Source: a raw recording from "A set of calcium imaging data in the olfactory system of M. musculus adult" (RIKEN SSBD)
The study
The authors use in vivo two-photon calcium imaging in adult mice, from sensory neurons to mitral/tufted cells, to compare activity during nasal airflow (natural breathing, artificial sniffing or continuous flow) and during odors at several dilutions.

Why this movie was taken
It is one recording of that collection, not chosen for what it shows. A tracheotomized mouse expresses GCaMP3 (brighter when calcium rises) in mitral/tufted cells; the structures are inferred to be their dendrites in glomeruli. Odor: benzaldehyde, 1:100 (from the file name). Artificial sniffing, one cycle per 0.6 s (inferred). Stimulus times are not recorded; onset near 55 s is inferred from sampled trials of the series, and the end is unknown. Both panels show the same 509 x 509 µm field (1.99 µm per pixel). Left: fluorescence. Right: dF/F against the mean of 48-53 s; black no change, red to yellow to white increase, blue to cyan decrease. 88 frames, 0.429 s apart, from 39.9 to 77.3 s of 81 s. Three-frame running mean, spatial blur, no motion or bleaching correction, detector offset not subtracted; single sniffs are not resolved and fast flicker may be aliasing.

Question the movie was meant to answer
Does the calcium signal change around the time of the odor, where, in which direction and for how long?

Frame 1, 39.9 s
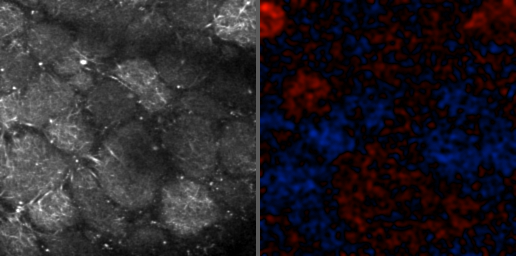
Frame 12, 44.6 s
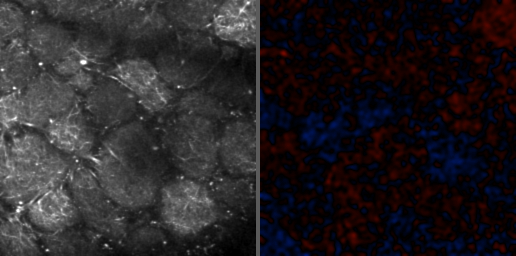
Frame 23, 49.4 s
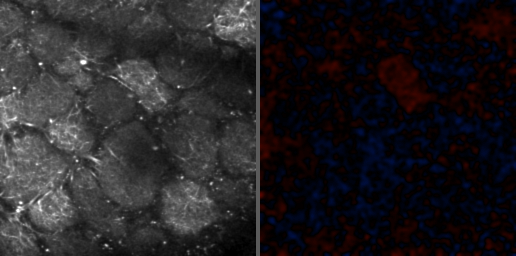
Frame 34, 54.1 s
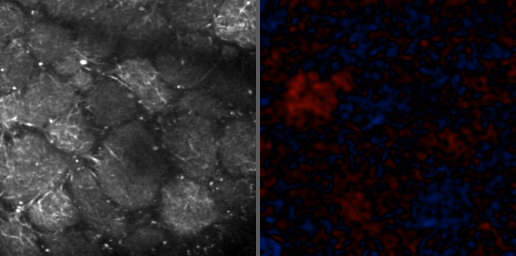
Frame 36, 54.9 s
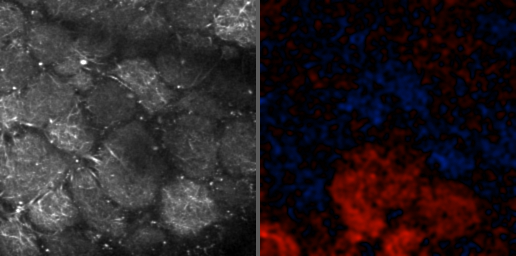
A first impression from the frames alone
Glomeruli that burst before odor are largely those suppressed during odor. Seen: before 54.9 s the clearest spontaneous rises are in the elongated patch (40.8-41.6 and 45.1-45.9 s), the edge glomerulus (39.9 s, weakly later), the elongated tuft (49.4 s), the round moderately labeled tuft (53.7-54.5 s) and, weakly, the large bright glomerulus. All five spend much of the odor period below baseline, while most strongly excited glomeruli were quiet beforehand. Inference: a decrease may be visible only where ongoing or airflow-driven firing exists to be lost, or these glomeruli may be an airflow-sensitive group whose drive the odor reduces. The match could also reflect that both kinds of event are easier to see in some tufts.

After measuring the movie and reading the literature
Odor-dimmed glomeruli also lose their sniff rhythm
Pre-odor bursts do not predict which smell-processing units the odor will dim, but all seven clearly dimmed units in this one field of view also lose part or nearly all of a faint rhythm locked to the artificial sniff, while eight of nine brightened units gain it in every trial.

What could not be tested comes first: no movie without airflow, with blank air or with another odor was available, and the probable source paper could not be read. So the driver of the rhythm below, and why it is lost, are untested.

Mitral/tufted glomeruli can be driven by odorless sniffing, so a glomerulus can visibly lose activity only if it had some. The first reader saw five glomeruli brighten before benzaldehyde and darken during it. The brightenings are genuine, and four of five are clearly below baseline later; the edge glomerulus is marginal, and three of five were first excited.

As a rule the match fails. Across 24 glomeruli, pre-odor variance does not predict the odor change (rho -0.25, p 0.25) and slow bursts give rho 0.06. The five stand out only in the movie in which they were picked (p 0.019; 0.19 and 0.80 elsewhere), although the odor map is nearly identical across trials (rho 0.90-0.98). Excited G14 is restless in every trial. One uncorrected test favours the reader (late level, rho -0.48, p 0.02); another goes the opposite way (early response, partial rho 0.41).

The inference about ongoing activity does better. All three trials carry a 0.66 Hz line, where a 0.6 s sniff must alias. Correcting for raster delay aligns 13 glomeruli from R about 0.54 to 0.86, unmatched in 5000 shuffles, whereas a true 0.66 Hz rhythm does not fit. Aliasing thus creates the apparent frequency, but not its glomerular map. During odor this line falls in 7 of 7 suppressed glomeruli in all three trials, nearly vanishing in the elongated and large bright tufts, and rises in all trials in 8 of 9 excited ones (rho 0.90, N=24). The fall survives division by current fluorescence, 7 of 7; the gain does not in two excited glomeruli. Frame averaging keeps about a fifth of the line, and a changed waveform or indicator nonlinearity could contribute.

Pacing is not shown to predict suppression. Four glomeruli that drop at onset have a strong line (p 0.001), but they were chosen after seeing the responses; across all 24 the relation is rho -0.33, p 0.12, -0.27 after brightness, and a split at any decrease gives p 0.91. One of the four, E15, keeps its rhythm, and strongly paced B12, L17 and bl23 are excited.

The nearest paper opened, PMC6597857, already says M/T suppression shows only when ongoing activity is high; PMC8059884 links suppression to reduced glutamate. What remains is a small extension in one field of one animal: suppressed glomeruli lose sniff-locking along with mean calcium. The dataset's fast strip scans, with airflow alone and several odors, could decide it.

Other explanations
Visibility: pre-odor SD rises with brightness (rho 0.23-0.49), the sniff line more (0.58-0.75). Explains much of who shows a line before odor (about 40%), but not a fall and rise within the same glomerulus.
Readout nonlinearity: low calcium may compress and high calcium expand the modulation, so line and mean are not independent. Dividing by current fluorescence leaves the fall in 7 of 7 but removes the gain in L17 and bl23 (0.82, 0.99). About 25%.
Changed waveform or timing: the three-frame mean passes about a fifth of the 1.667 Hz component, and only the fundamental was measured; a sharper or shifted waveform could alter the line without a loss of activity. About 15%.
Baseline coupling: low-percentile baseline removes only TL among the five. About 5%.
Motion: drift <=0.2 px, glomerulus-shaped uniform phase, opposite changes in neighbours. About 5%.
Suppression by lateral inhibition versus loss of sensory drive: not separable here.

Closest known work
Nearest, opened: PMC6597857. Same: suppression of M/T calcium is 'only apparent when ongoing activity ... is sufficiently high'. Different: single cells and inhalations, not glomeruli compared by their clean-air sniff line. Left as new: 7 of 7 suppressed glomeruli losing that line, in one field.
PMC8059884 (opened): M/T suppression usually accompanied by reduced glutamate, read as reduced excitatory drive; no pre-odor pacing comparison in the passages read.
PMC7378796 (opened): sniff-locking of M/T calcium and spikes; no glomerulus-wise link to suppression in passages read.
PMC3610170 (opened): sniff-driven M/T glomerular signals, including during clean air; no suppression analysis in passages read.
PMC11908152 (opened): odor-suppressed M/T glomeruli, benzaldehyde among the odors; no baseline predictor in passages read.
Diaz-Quesada 2018, Economo 2016, Kollo 2014: cited in PMC6597857 for suppression of ongoing activity; not opened.

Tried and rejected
Pre-odor skewness: does not repeat (rho -0.33 to 0.23). Slow bursts as predictor: null. Largest rise vs 70-77 s level: rho -0.48, p 0.02, uncorrected, and slow power alone rho -0.18, p 0.40. Slow power vs EARLY response: positive, partial rho 0.41, p 0.046, opposite to the finding. Line amplitude vs deepest 3 s block: rho -0.49, p 0.015, brightness-partial -0.36, p 0.08. Line amplitude as general predictor of suppression: not established. True 0.66 Hz rhythm: rejected. Other frequencies (0.2, 0.3, 0.4, 0.5, 0.9, 1.05 Hz): no significant excess in the four early-suppressed glomeruli; significantly lower at 0.2 Hz; slightly higher, p 0.27, at 1.05 Hz. ROI shrinkage by 3 px, growth by 2 px, and inclusion of d24: same conclusions. My first draft gave the four-glomerulus contrast too much weight and is narrowed here.

